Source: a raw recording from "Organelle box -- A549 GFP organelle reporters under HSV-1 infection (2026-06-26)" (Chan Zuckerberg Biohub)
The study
Live A549 human lung adenocarcinoma cells, each well carrying one GFP-tagged organelle marker, are left uninfected or given mCherry-tagged herpes simplex virus 1 (HSV-1) at MOI 3 and imaged on a spinning-disk confocal. For this marker there are 32 infected fields (wells B5, C5) and 9 uninfected fields (well A5).

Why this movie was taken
It is one infected field of a systematic collection following organelle reporters with and without virus; it was not chosen for what it shows and may be uneventful. Top left: GFP-tagged G3BP1, a stress-granule marker, as a maximum projection that may not span the whole cell depth. Top right: label-free phase, one plane. Bottom left: viral mCherry, which fills infected cells, one plane. Bottom right: Hoechst (DNA), one plane. Seven frames, at 0, 3, 6, 9, 12, 15 and 18 h after virus was added; 0.352 µm per pixel. Fluorescence has fixed contrast and gamma 0.7, and the brightest parts can saturate. Bleaching, drift and focus are uncorrected. Cells can move, divide or detach unseen between frames, and fields of one well may overlap.

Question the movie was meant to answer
Over 18 h after HSV-1 is added, do the G3BP1 signal, cell shape, viral mCherry and DNA stain change, and if so when and in which cells?

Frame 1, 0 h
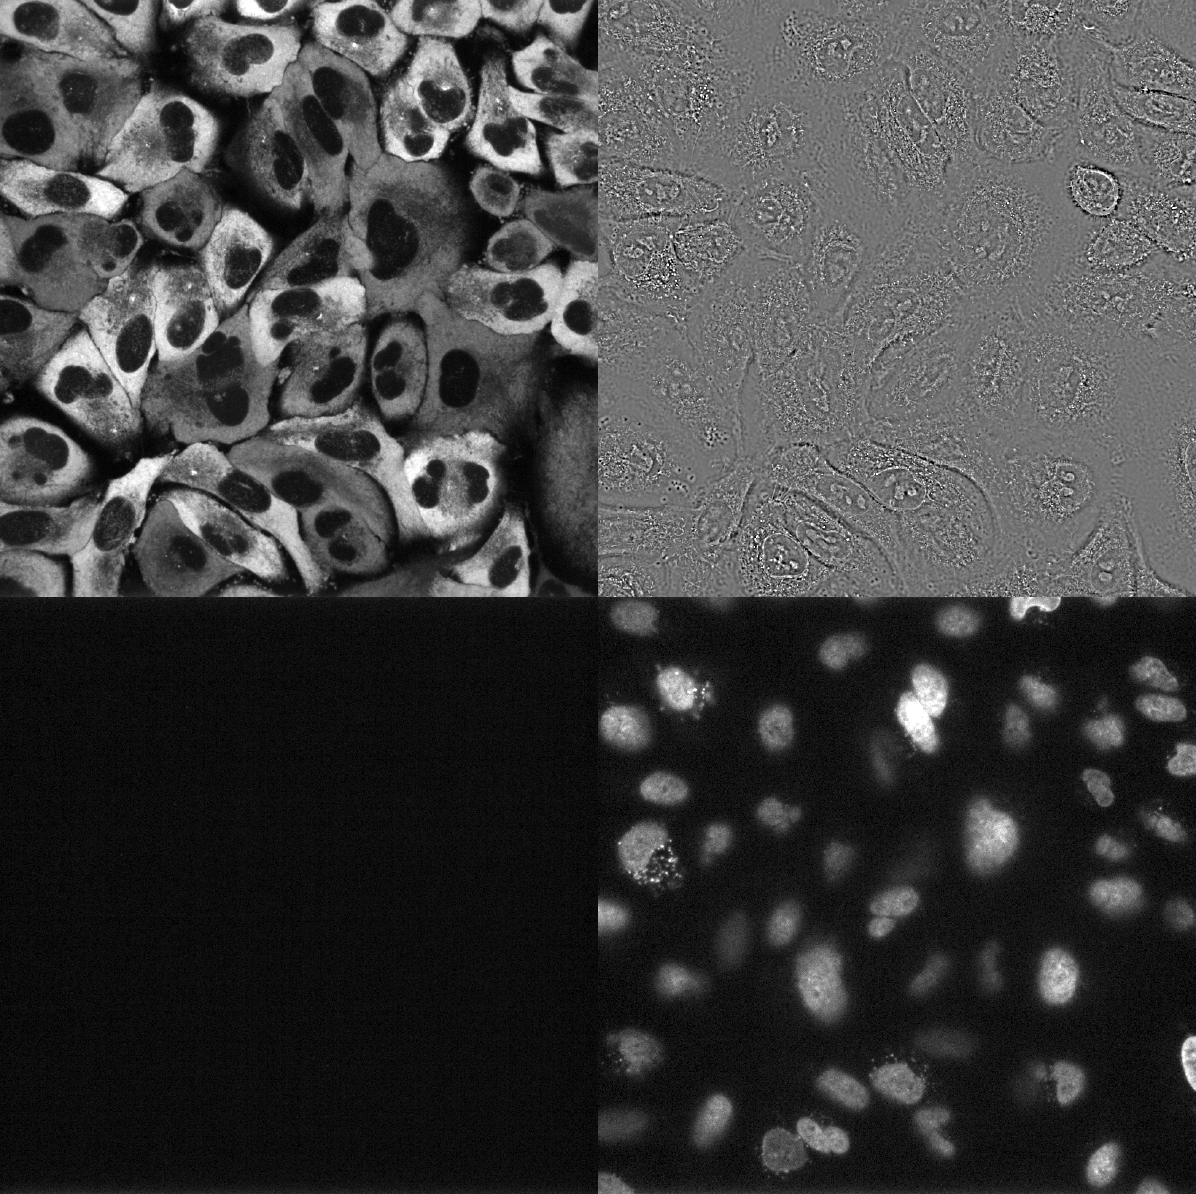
These A549 cells form a nearly confluent epithelial sheet in which G3BP1, an RNA-binding protein, is free in the cytosol. In other work, when stress kinases such as PKR phosphorylate eIF2α and translation initiation stalls, G3BP1 binds the released mRNA and condenses with it into stress granules within minutes. HSV-1 replicates its DNA in the nucleus and makes double-stranded RNA that can activate PKR, but its ICP34.5, Us11 and vhs proteins counter that response. The experiment therefore asks whether infected cells form granules or the virus keeps G3BP1 dispersed, while mCherry reports viral gene expression.

At 0 h the cells look unstressed. G3BP1 fills the cytoplasm smoothly and is largely excluded from nuclei, with only rare specks in a few cells, too sparse to indicate a stress-granule response. Its level differs severalfold between neighbours, probably from unequal reporter expression. Most cells are flat and spread with visible nucleoli; one or two are small and rounded. Many nuclei are lobed or paired, suggesting the aneuploidy or failed divisions common in tumour lines. Hoechst also marks puncta beside a few nuclei, perhaps dye in endolysosomes or DNA debris. No cell shows mCherry, as expected before viral genes are expressed; its absence does not show which cells virus has reached.

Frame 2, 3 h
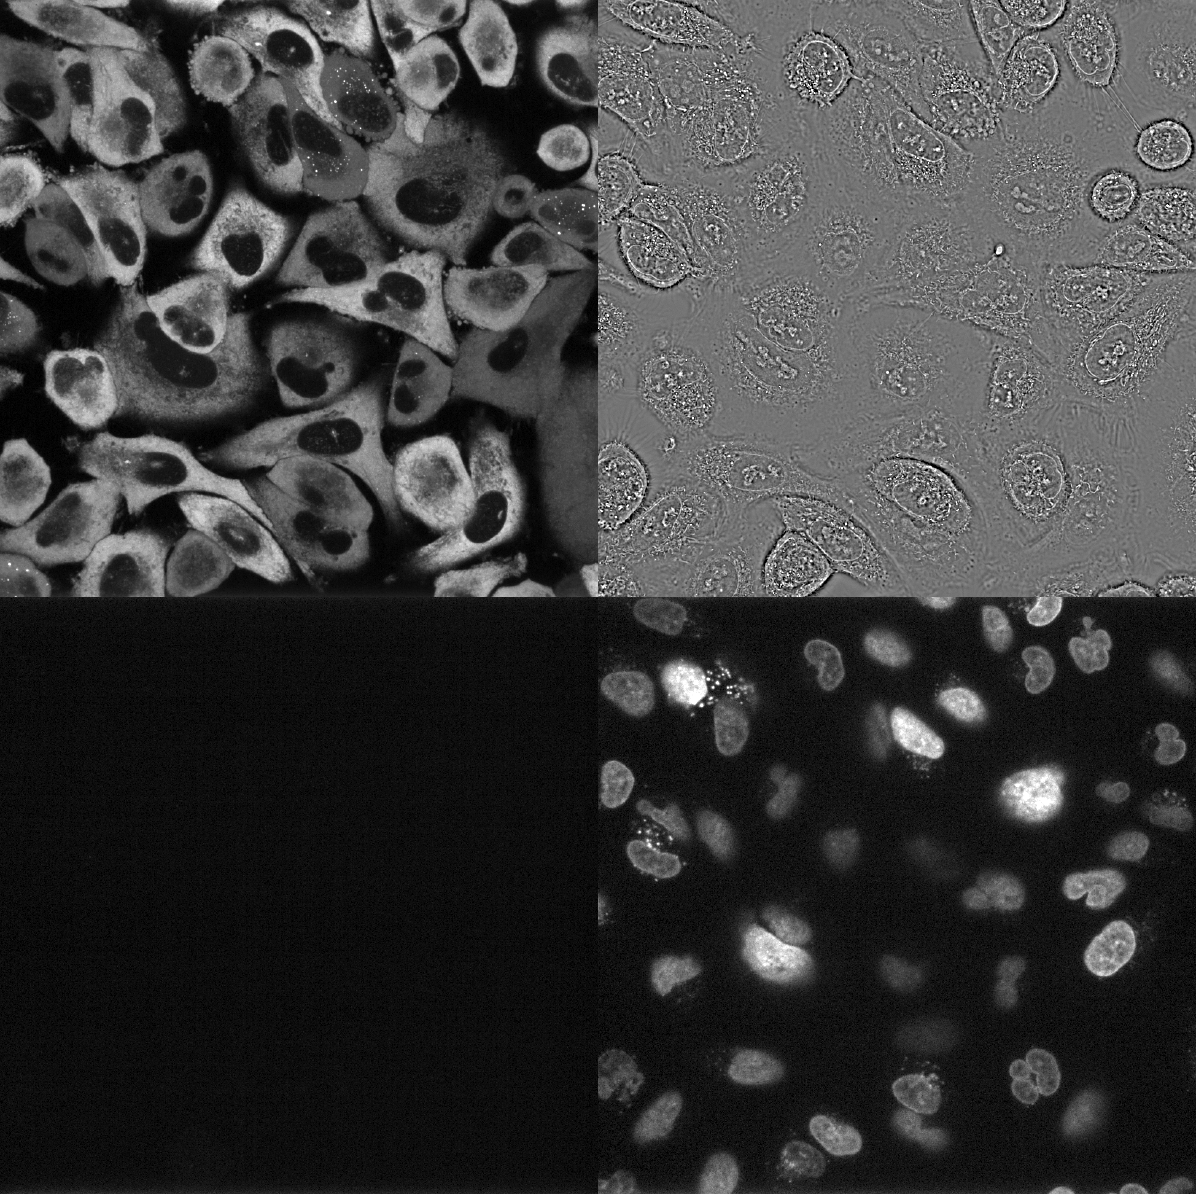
The monolayer is losing cohesion: many cells have pulled in their margins since 0 h, opening gaps, and some have become compact, with one rounded cell trailing a thin retraction fibre. Its lobed, uncondensed nucleus argues against mitosis. The cell-covered area falls from about 88% to 79%, whereas cells in uninfected fields keep spreading over the same hours. That favours early HSV-1 remodelling of the cytoskeleton and adhesions over handling common to all wells, although the uninfected fields start sparser. G3BP1 over the nuclei of contracted cells probably reflects cytoplasm above them in the projection rather than nuclear entry.

G3BP1 remains diffuse in most cells, so there is no population-wide stress-granule response. A few, mostly dim cells now contain many small bright puncta in otherwise smooth cytoplasm. These may be small stress granules. Hoechst puncta lie in similar regions of at least two, but the individual puncta do not coincide, which argues against Hoechst-stained endolysosomes.

Some nuclei have brighter Hoechst rims, which could be early chromatin marginalisation or a focus difference. mCherry is still undetectable, so none of these changes can yet be tied to infected cells.

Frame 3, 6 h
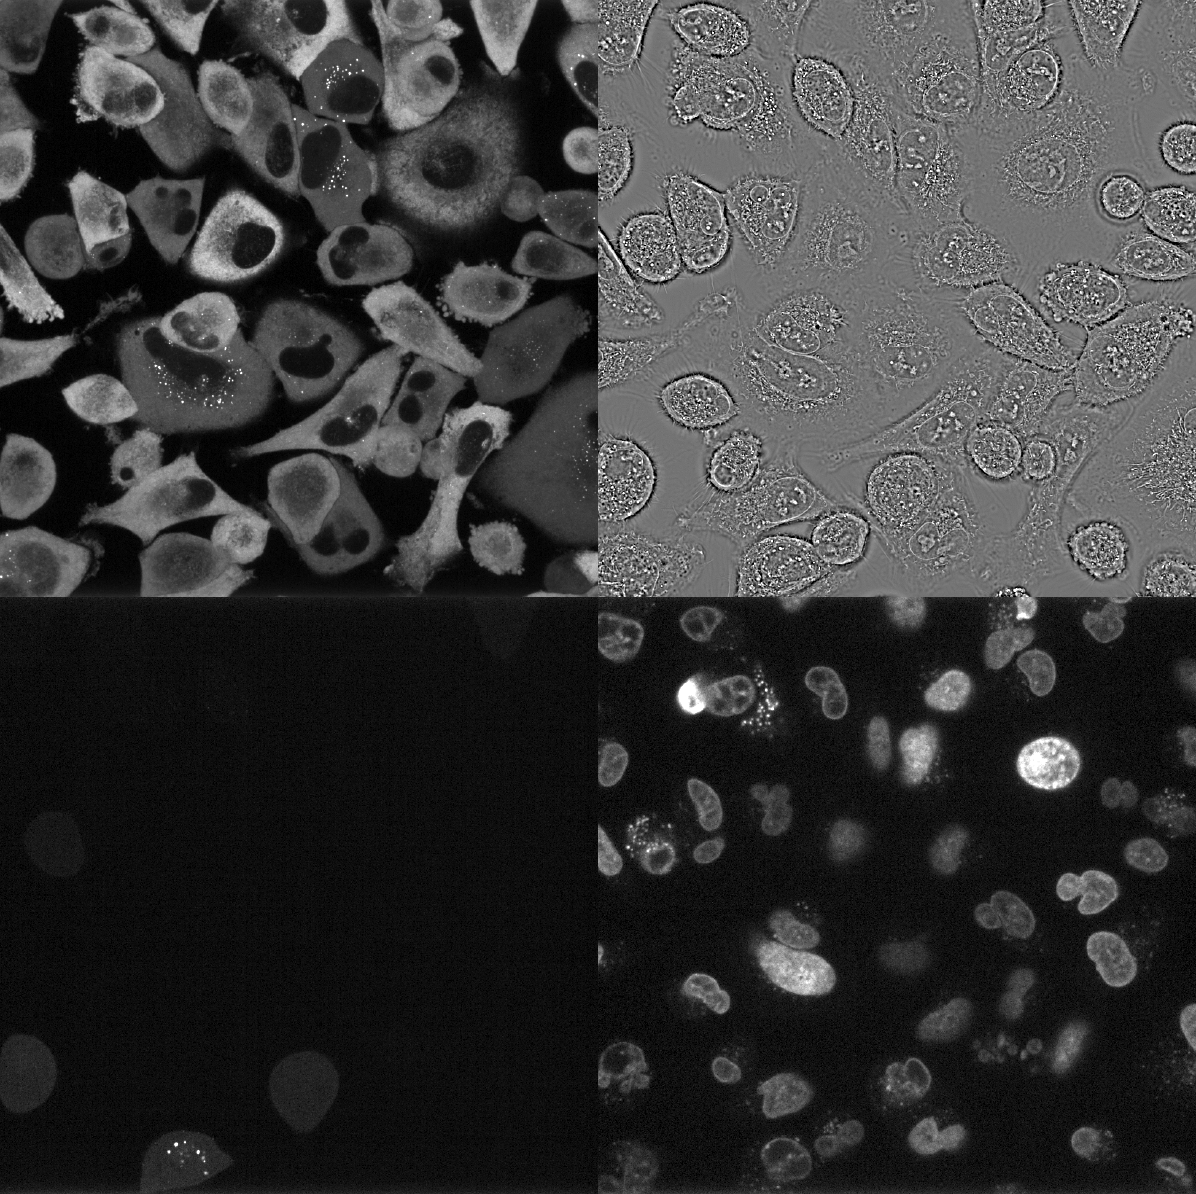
Viral gene expression has become detectable. Faint mCherry fills about five cells, and those clearly in view are mostly compact or rounded. Several have bright chromatin rims around a paler interior, strengthening the earlier marginalisation reading: in other HSV-1 work, replication compartments push host chromatin outward (PMC5378911). Similar rims in mCherry-negative cells could mean infection below detection, or focus differences.

G3BP1 stays diffuse in most mCherry-positive cells, consistent with viral suppression of the PKR response, or with stress never being triggered. One positive cell has bright mCherry puncta without matching G3BP1 foci; they lie over its nucleus, so nuclear aggregates of the reporter or overlying vesicles are possible.

The clearest new G3BP1 puncta are in a large, spread, mCherry-negative cell, clustered beside its nucleus in cytoplasm that was free of them at 3 h. No Hoechst puncta match them, which favours G3BP1 condensation over Hoechst-stained vesicles, though endolysosomal GFP remains possible.

Contraction has spread well beyond the mCherry-positive cells, leaving wider gaps, blebbed margins and retraction tails. Uninfected fields do not contract over these hours, so much of it is probably infection below detection or a response to infected neighbours rather than handling stress.

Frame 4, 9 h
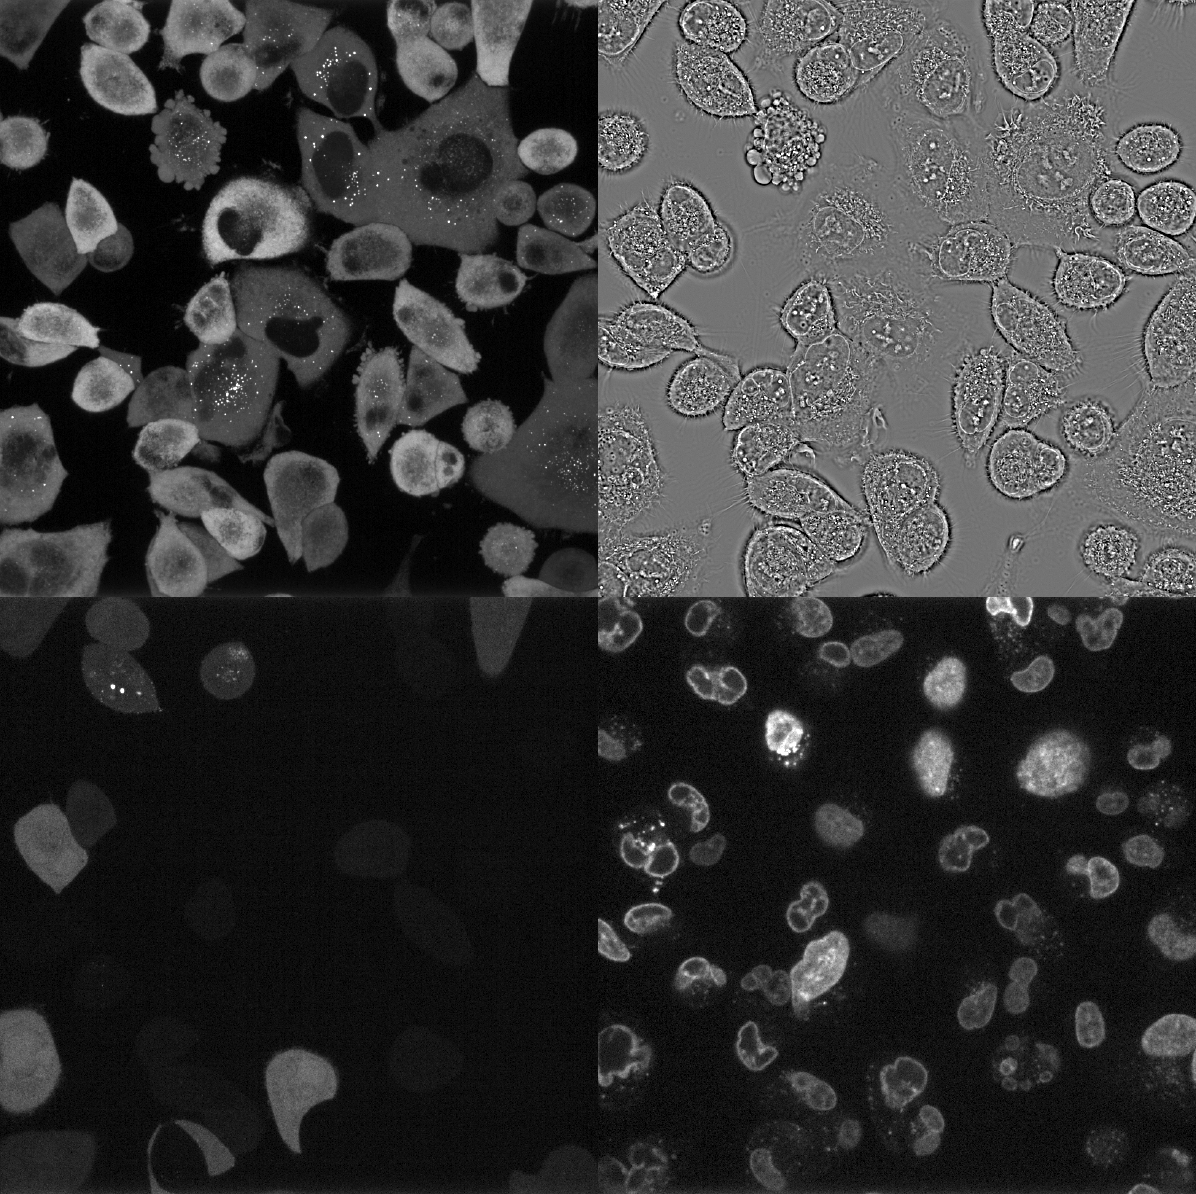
Infection is becoming productive in more cells. mCherry now fills several cells brightly and many others faintly, and some of the faint ones were already compact but mCherry-negative at 6 h, so part of the early contraction was probably infection below detection. Ringed chromatin with paler interiors now coincides with mCherry in most clear cases, which supports viral marginalisation over a focus effect.

G3BP1 is dividing the population. It stays diffuse in most mCherry-positive cells, including two of the brightest, while puncta have appeared or multiplied in large, spread, mCherry-negative cells whose nuclei lack rims, including two that were nearly free of them at 6 h. This fits viral suppression of condensation, with stress in uninfected or barely infected neighbours, although thin, dim cells also make puncta easier to see. The separation is incomplete: one bright mCherry cell contains a few G3BP1 puncta.

One mCherry-negative cell is ringed by large blebs around a compact, bright nucleus and also contains G3BP1 puncta. Its cortex is detaching from the membrane, which could be apoptotic or reversible blebbing. The bright Hoechst dots beside its nucleus were already there at 3 h, so they are not evidence of nuclear fragmentation.

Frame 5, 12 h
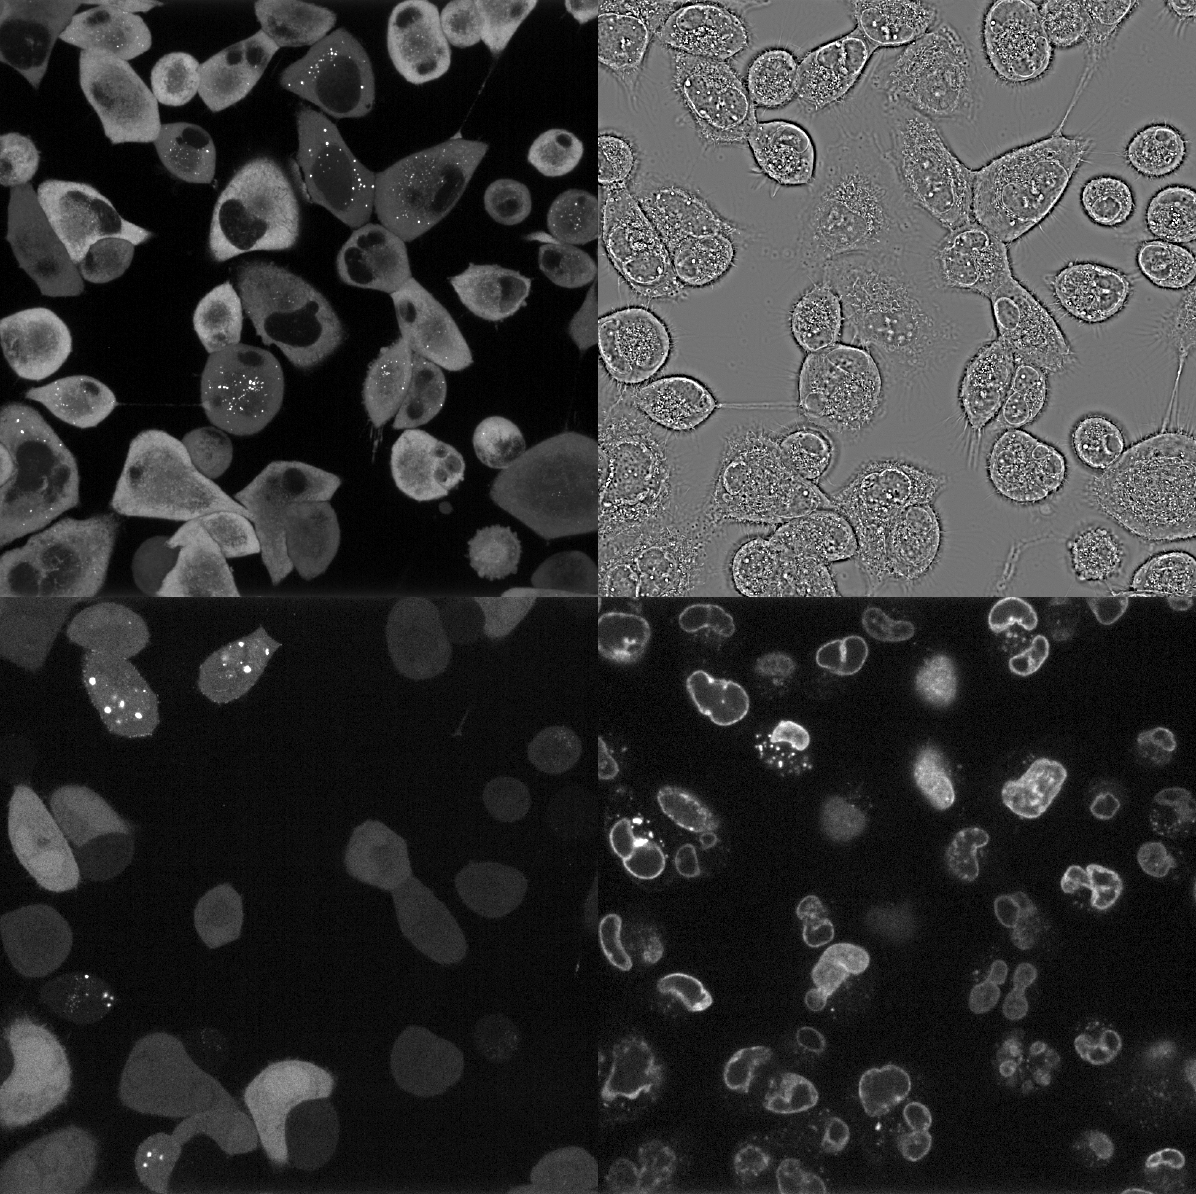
Infection is advancing through the population: viral gene expression now reaches many cells that were faint or mCherry-negative at 9 h, and chromatin rings around pale interiors are sharper, consistent with enlarging replication compartments. Bright mCherry puncta have multiplied in several cells. Many lie inside the chromatin ring, so nuclear assemblies or aggregates of the reporter fit these better than endolysosomes, unless vesicles overlie the nucleus.

Cell shape no longer tracks infection simply. Some mCherry-positive cells have re-spread, clearing G3BP1 from over their nuclei, while mCherry-negative neighbours have contracted, including one that rounded up with its G3BP1 puncta intact.

G3BP1 still stays mostly diffuse in infected cells and punctate in negative ones. However, puncta have largely faded in two spread cells with no clear mCherry, from about thirty to almost none in the largest, which could reflect dissolving stress granules or focus. One faint mCherry cell has G3BP1 and mCherry puncta in the same region, but they do not coincide, so they are probably separate structures.

The blebbing cell has withdrawn its blebs and become smooth without fragmenting, so its blebbing was reversible.

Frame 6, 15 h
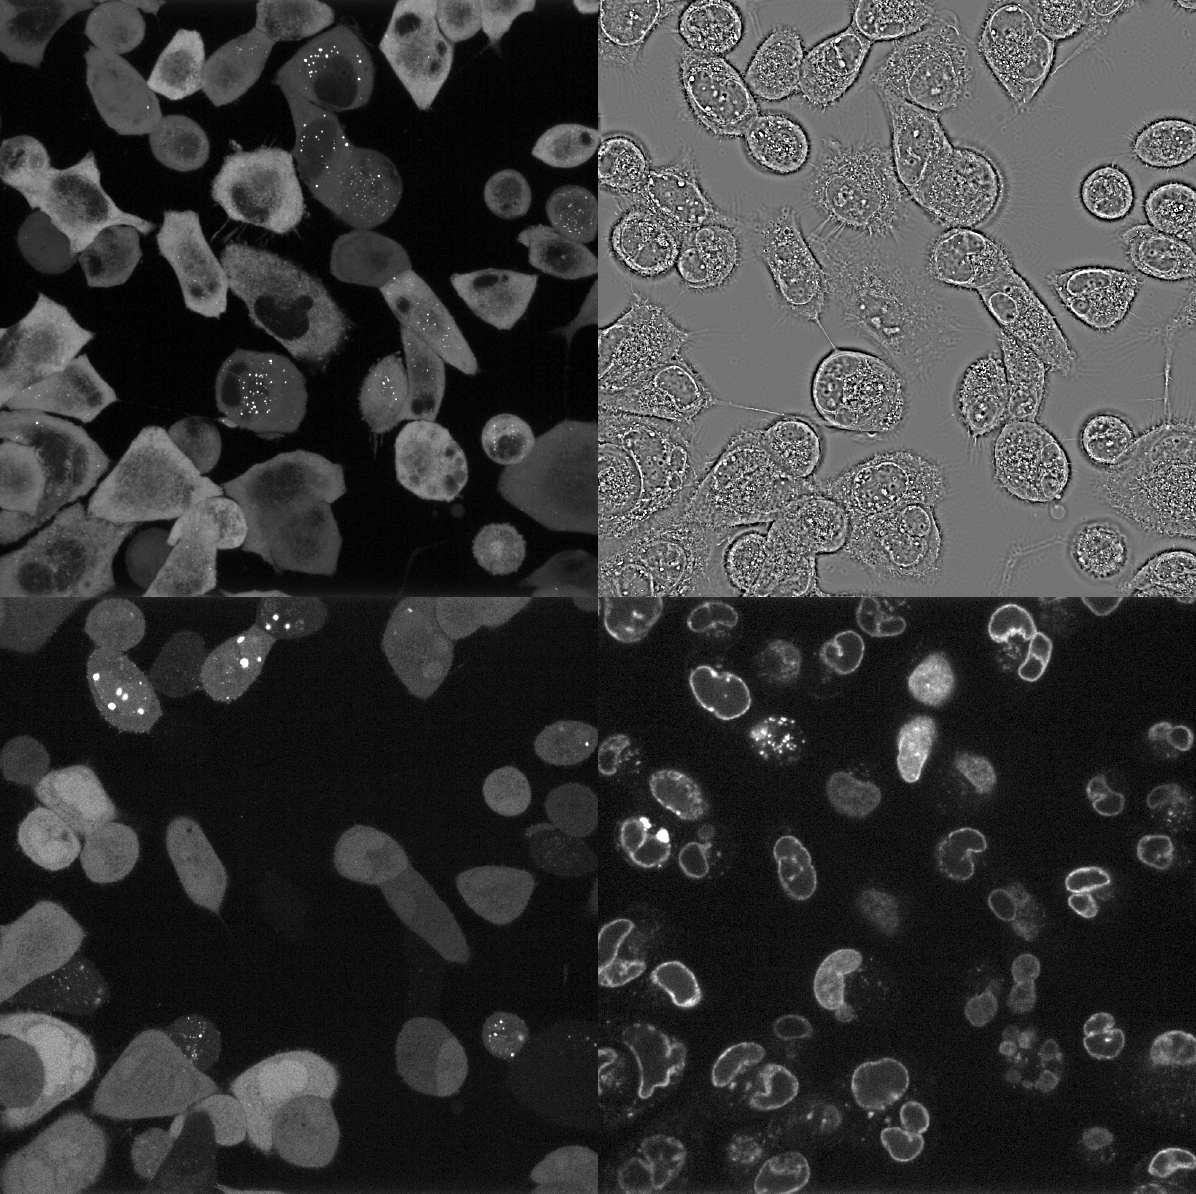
Infection keeps spreading through viral gene expression without visible lysis: mCherry strengthens in many cells and appears faintly in others that were negative at 12 h. Two of these are the large spread cells whose G3BP1 puncta had faded by 12 h, so loss of condensates came before detectable mCherry, as if viral suppression, or the end of the stress, preceded reporter expression. A third cell, the one that had blebbed, has now lost most of its puncta with mCherry barely above background.

Other mCherry-negative cells with rimless nuclei keep bright G3BP1 puncta, even as one rounds up. Another negative cell contracts, leaving retraction fibres, while several infected cells re-spread or elongate, so rounding is a poor readout of infection here. The split is also imperfect: an elongated mCherry-positive cell, nearly smooth at 12 h, now has scattered G3BP1 puncta, suggesting incomplete suppression. In a small round cell G3BP1 and mCherry puncta both increase but do not coincide.

G3BP1 has changed compartment in some infected cells. In two with ringed chromatin, its cytoplasmic level has dropped and the nuclear interior now matches it, where the nucleus was darker at 12 h. This suggests a failing nuclear barrier or altered transport, although overlying cytoplasm could add to the projection. Bleaching is an unlikely main cause of the dimming, since uninfected fields hold their G3BP1 level.

